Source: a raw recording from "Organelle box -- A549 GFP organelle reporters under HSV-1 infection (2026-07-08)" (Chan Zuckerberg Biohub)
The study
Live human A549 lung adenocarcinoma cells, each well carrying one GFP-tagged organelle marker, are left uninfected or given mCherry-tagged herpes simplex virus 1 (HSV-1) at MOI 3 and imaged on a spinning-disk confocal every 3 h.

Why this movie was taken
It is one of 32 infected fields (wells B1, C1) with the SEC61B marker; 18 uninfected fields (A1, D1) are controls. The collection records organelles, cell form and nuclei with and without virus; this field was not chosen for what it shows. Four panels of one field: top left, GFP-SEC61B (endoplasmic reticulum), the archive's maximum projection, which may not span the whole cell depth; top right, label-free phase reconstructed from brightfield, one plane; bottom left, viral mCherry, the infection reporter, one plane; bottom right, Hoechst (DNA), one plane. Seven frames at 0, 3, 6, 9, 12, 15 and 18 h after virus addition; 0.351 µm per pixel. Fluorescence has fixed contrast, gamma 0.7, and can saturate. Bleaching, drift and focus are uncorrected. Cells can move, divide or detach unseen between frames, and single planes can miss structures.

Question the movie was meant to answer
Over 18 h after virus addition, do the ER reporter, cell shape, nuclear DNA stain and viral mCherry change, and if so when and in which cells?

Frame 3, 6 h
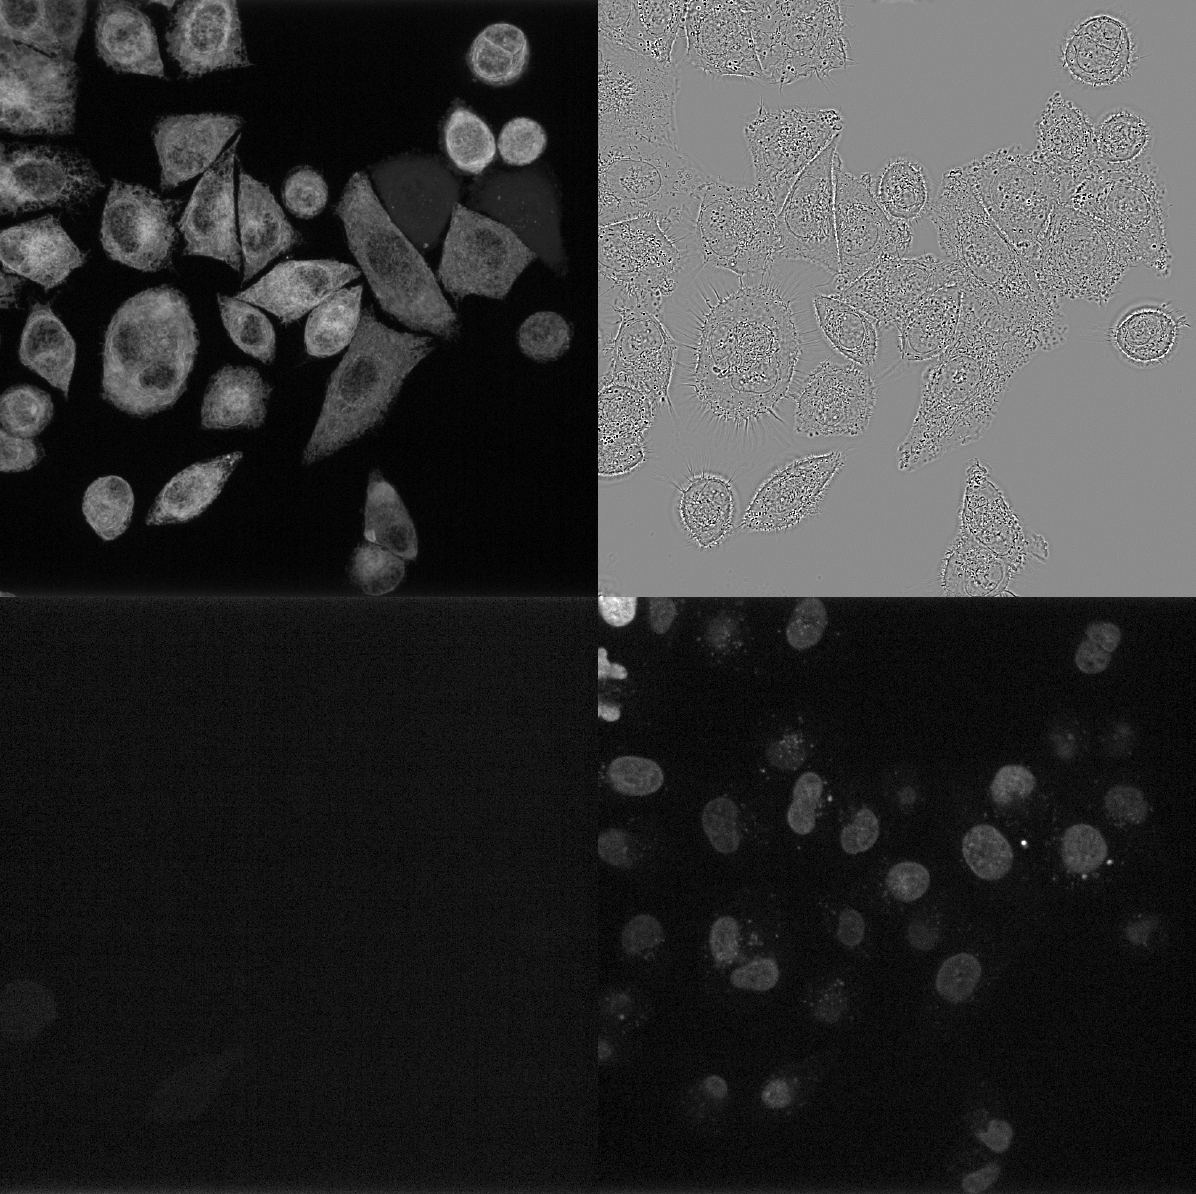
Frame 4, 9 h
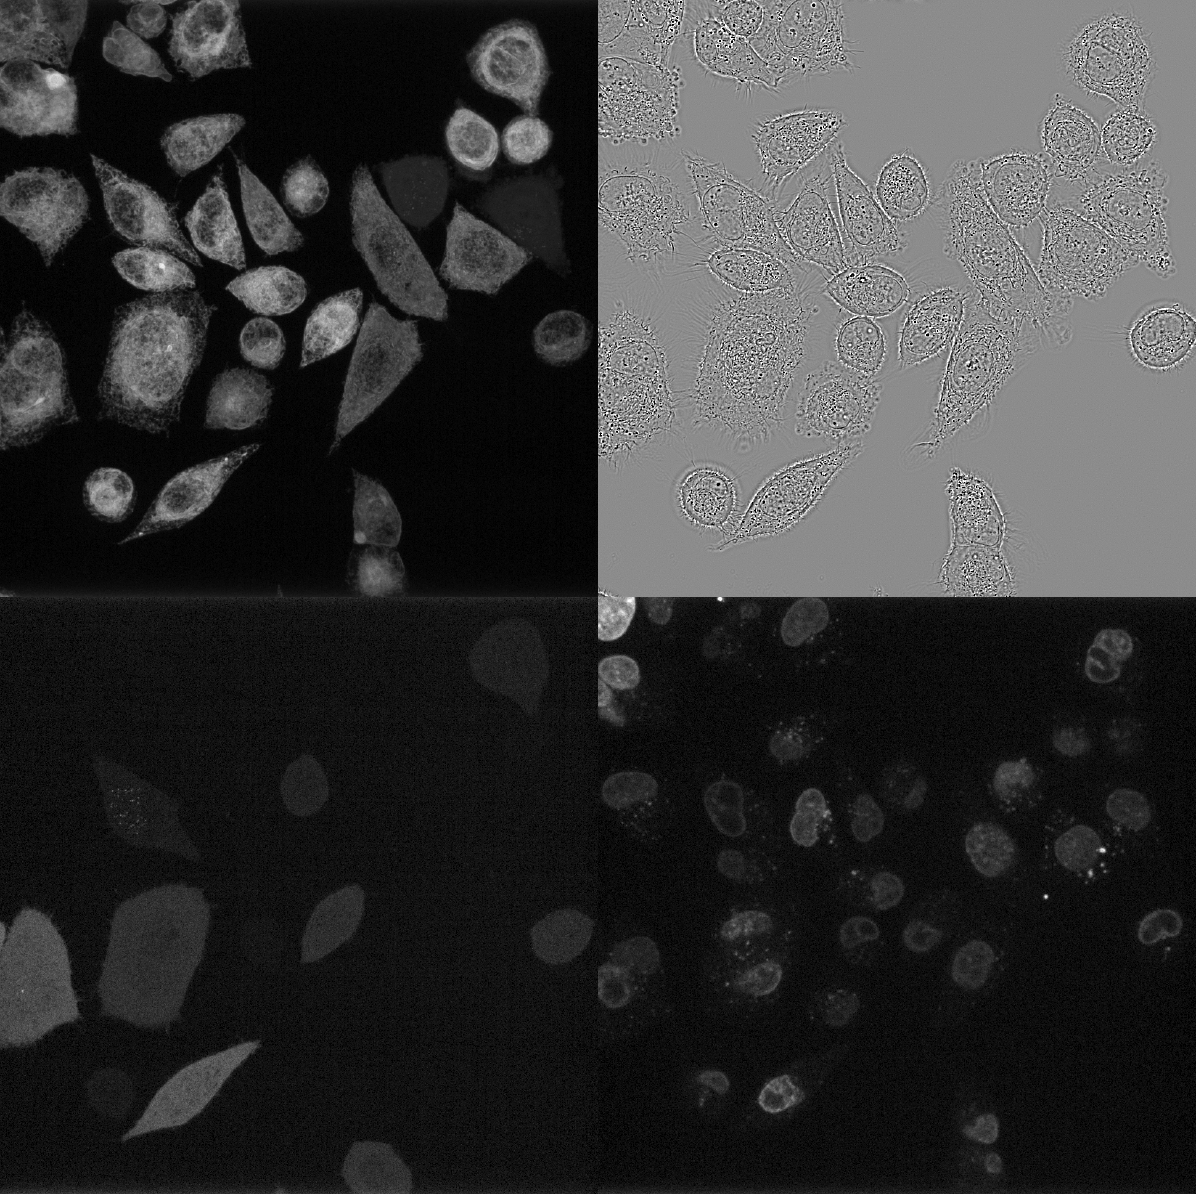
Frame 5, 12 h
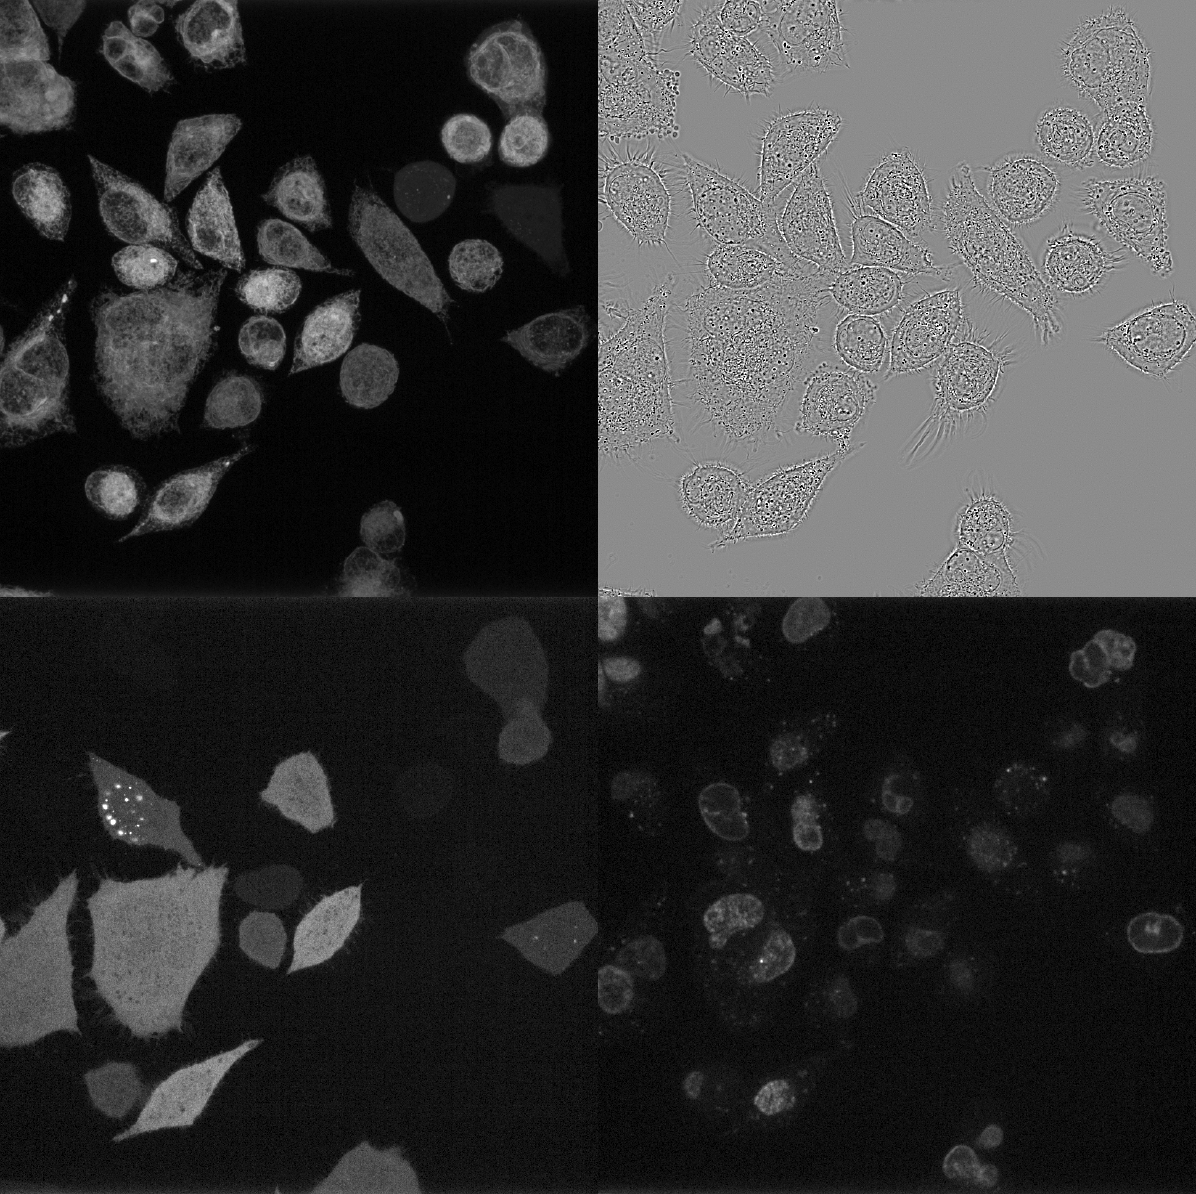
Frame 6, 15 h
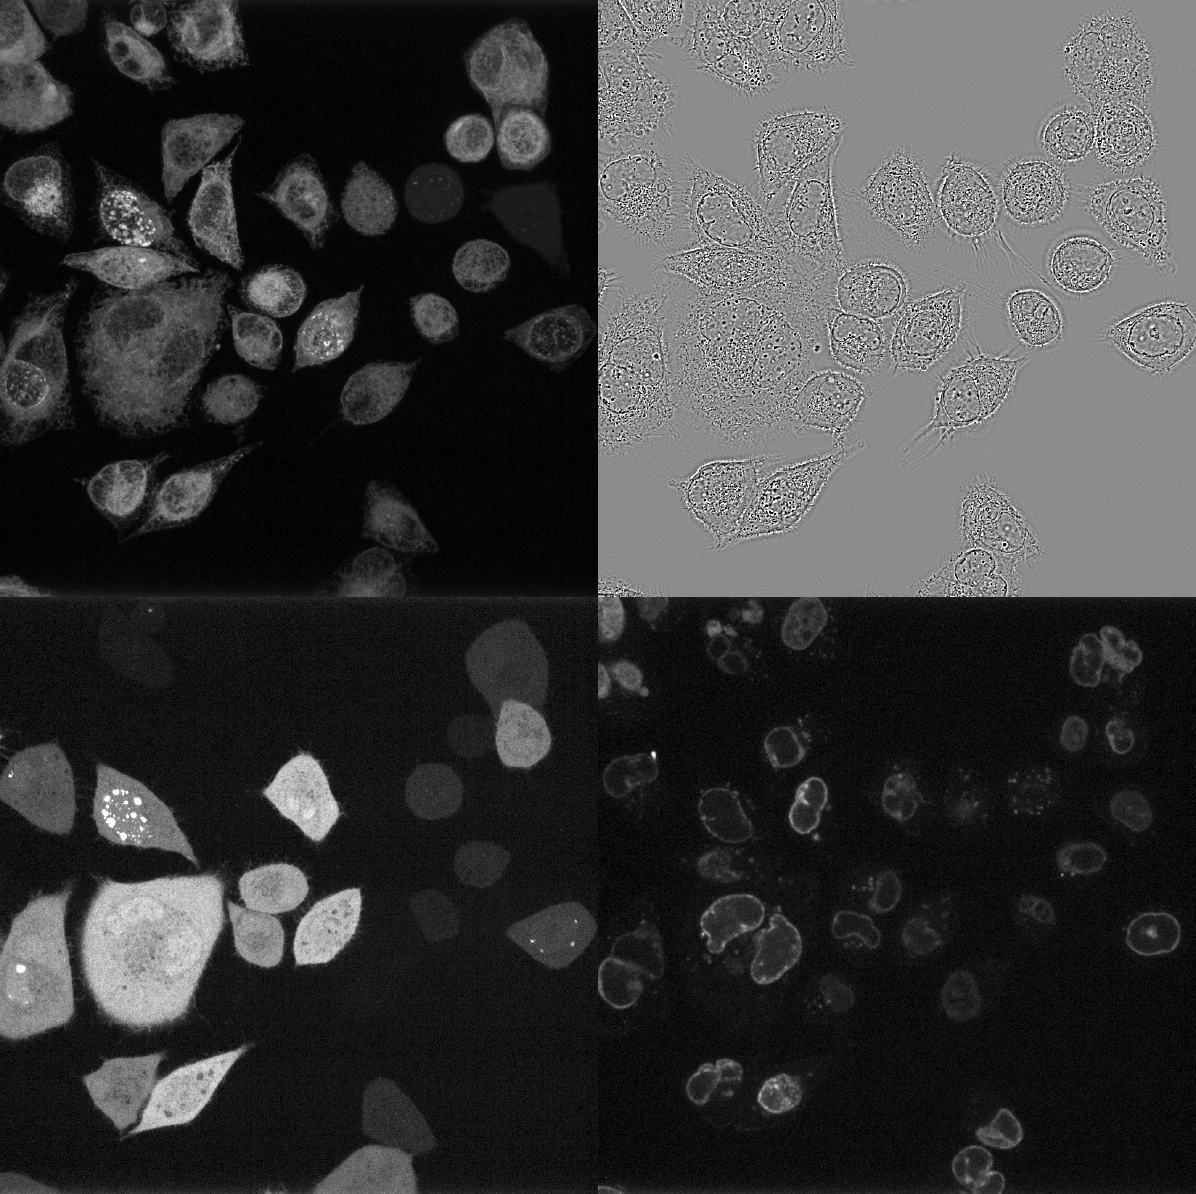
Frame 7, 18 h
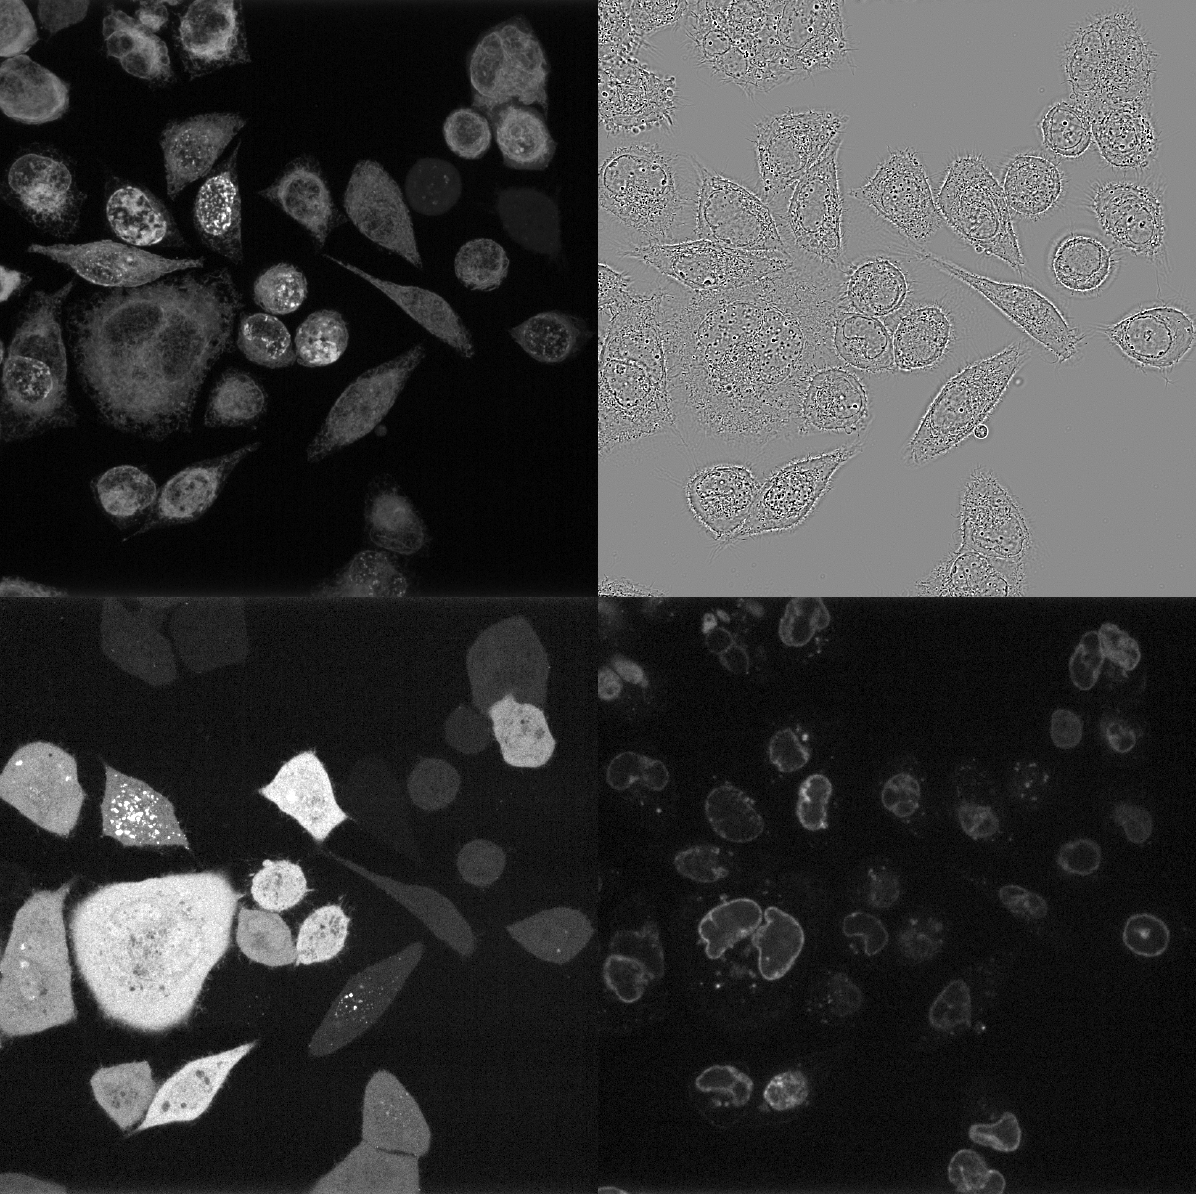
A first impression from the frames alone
MCherry gathers into bodies in dim-to-moderate cells while the brightest cells stay diffuse. Frames: the elongated cell has fine dots over its nucleus at 9 h, when its diffuse mCherry is barely visible. The lower spindle has nuclear-region dots at 18 h, also in faint mCherry. The giant, lens-shaped and formerly round cells become far brighter without comparable bodies. The elongated cell's diffuse signal also appears not to keep rising from 15 to 18 h while neighbours brighten. Knowledge: simple aggregation or condensation of one protein usually becomes more likely as its concentration rises, the opposite of this pattern. Inference: bodies may need a nuclear scaffold, a different viral stage, a tagged viral protein with binding sites, or a variant virus. The reporter may therefore report two different states. Few cells show it, and intensities were judged by eye.

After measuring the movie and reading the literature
Viral mCherry clumps in a minority of cells
In 16 of 100 tracked cells infected with a red-tagged herpesvirus the red signal gathered into bright dots while most neighbours stayed smooth, and the amount of smooth red signal did not separate the two groups, although dots in the very brightest cells could not have been detected.

First, what went against the finding. The claim that dim cells form bodies while the brightest stay diffuse does not hold across four infected movies. Diffuse mCherry and spot number are uncorrelated at every time (rho -0.05 to 0.13), and tracks with bodies peak no dimmer than the rest (183 against 159, p=1.0). In the elongated cell, bodies grow as its diffuse signal rises, and that signal rose 21% from 15 to 18 h, so no plateau is supported. In cells above 600 units the measurement is blind: pasted bodies were detected in 0 of 12. The smoothness of the giant and other brightest cells at 18 h is therefore not evidence.

What is seen: mCherry bodies are real in the elongated cell from 9 h, and nearly all lie inside its Hoechst outline (4/4, 20/22, 23/23 at 9, 12, 15 h). Other bodies were not all mapped to nuclei. At least three spots appeared in 16 of 100 tracks, in all four infected movies and both wells, and none were seen in one uninfected control. At matched diffuse level (120-600), 10 of 54 tracks had such spots and 40 had none. Pasted bodies were found in 49-55 of the 64 smooth cell-frames there, so detection explains only part of the difference. Diffuse reporter level does not separate the groups. This partly supports the reader's inference that something else matters.

What is untested: the cause. A tagged structural or nuclear-binding protein is the likeliest source, by inference. Edge dots are commoner in body-bearing tracks (11/14 against 14/51), but that test shares pixels with the spot score. A rough Hoechst-rim stage score did not differ (p=0.88), a weak argument against stage alone. The record does not name the tag, and no genotype, z-stack or stain is available.

Could processing have produced it? mCherry is a single plane, not a projection or average, so it can miss bodies but does not pile them up. Fixed contrast, gamma and saturation can hide bodies in bright cells and do contribute to the apparent contrast. They cannot create bodies in dim cells. The GFP projection was used only to test bleed-through. Three-hour sampling can miss switches.

The nearest paper opened, PMC3432071, already reports nuclear aggregates of tagged VP26 that vary with tag, cell type and time. What is left is a per-cell comparison with diffuse level for an unidentified tag. The next steps are to identify the tag, test plaque-purified stock and image z-stacks.

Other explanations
1. Brightest cells have hidden bodies (display saturation, shot noise, single plane): about 70% likely to contribute to the claimed dim/bright contrast. For: 0 of 12 pasted detections above 600. Against: it does not explain smooth cells at 120-600, where 49-55 of 64 pasted sets were detected. Out-of-plane or fainter bodies remain possible there.
2. Infection stage alone: about 25%. For: 4 frame pairs go from 1-2 spots to at least 3, and bodies grow with time in the elongated cell. Against: a Hoechst rim/centre score, a rough stage proxy, did not differ at diffuse 120-600 (1.11, n=13, against 1.05, n=49, p=0.88; 20 of 49 smooth at or above the body-bearing median). The automatic nuclear outline was not validated, so this null is weak.
3. Plain concentration-driven condensation with one threshold: about 10%. For: bodies rise with reporter inside the elongated cell. Against: spots at diffuse about 22 there, 40 of 54 tracks without spots at 120-600. Diffuse mCherry need not equal the concentration of the protein that condenses.
4. GFP bleed-through, camera or display artefact making the bodies: under 3%. Against: bodies precede the GFP granules, near-zero correlation, none in the control.
5. Lysosomal mCherry or debris: about 20% for cytoplasmic and edge dots; unlikely for the nuclear set.

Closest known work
Nearest: PMC3432071 (opened, passages). Tagged VP26 in HSV-1 forms nuclear aggregates; frequency depends on fluorescent tag, its position, cell type and progression of infection. Same: nuclear fluorescent bodies in some infected cells. Differs: known fusion; the passages read do not compare diffuse level with bodies in single live cells. Left as new: only that comparison, in A549, with an unidentified tag.
PMC4664988 (opened, passages): review; 'assemblons' as dead-end capsid-protein aggregates, dimerising tags aggregate at lower expression; mixed plaque types and putative compensatory mutations in PRV VP26-fusion recombinants. Differs: no such per-cell comparison in passages read.
PMC10883806 (opened, passages): mRFP-VP26/gM-pHluorin HSV-1, nuclear red signal and particle clusters at the cell edge at 6-7 h. Differs: known capsid tag.
PMC7948757 (opened, passages): infection stages from dual reporters, with wide cell-to-cell spread. Differs: different tags, no body/smooth split in passages read.
PMC6570482 (opened, passages): ICP4-YFP single-cell variability. Different reporter.
PMC2913958 (abstract only): VP26 mutation with nuclear aggregation of mutant capsids.

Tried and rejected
Correction: the earlier draft's cell-frame count included regions since removed (main 18 h labels 33, 40, 44; 15 h label 23); a check recounts 23 of 161 cell-frames at 12-18 h, about one in seven. The inverse rule, the elongated-cell plateau and GFP bleed-through were tested and rejected or found unsupported. First metric run gave no output. The segmentation merges some touching cells, drops others and may split tracks, so 100 tracks is approximate; giant, lens and left-spread levels come from hand-placed 17-pixel boxes, and the left-spread box moved between 12 and 15 h. The elongated cell's 18 h body split failed and is not used. The at-least-3-spot threshold misses cells with few bodies. Fields within a well may overlap.

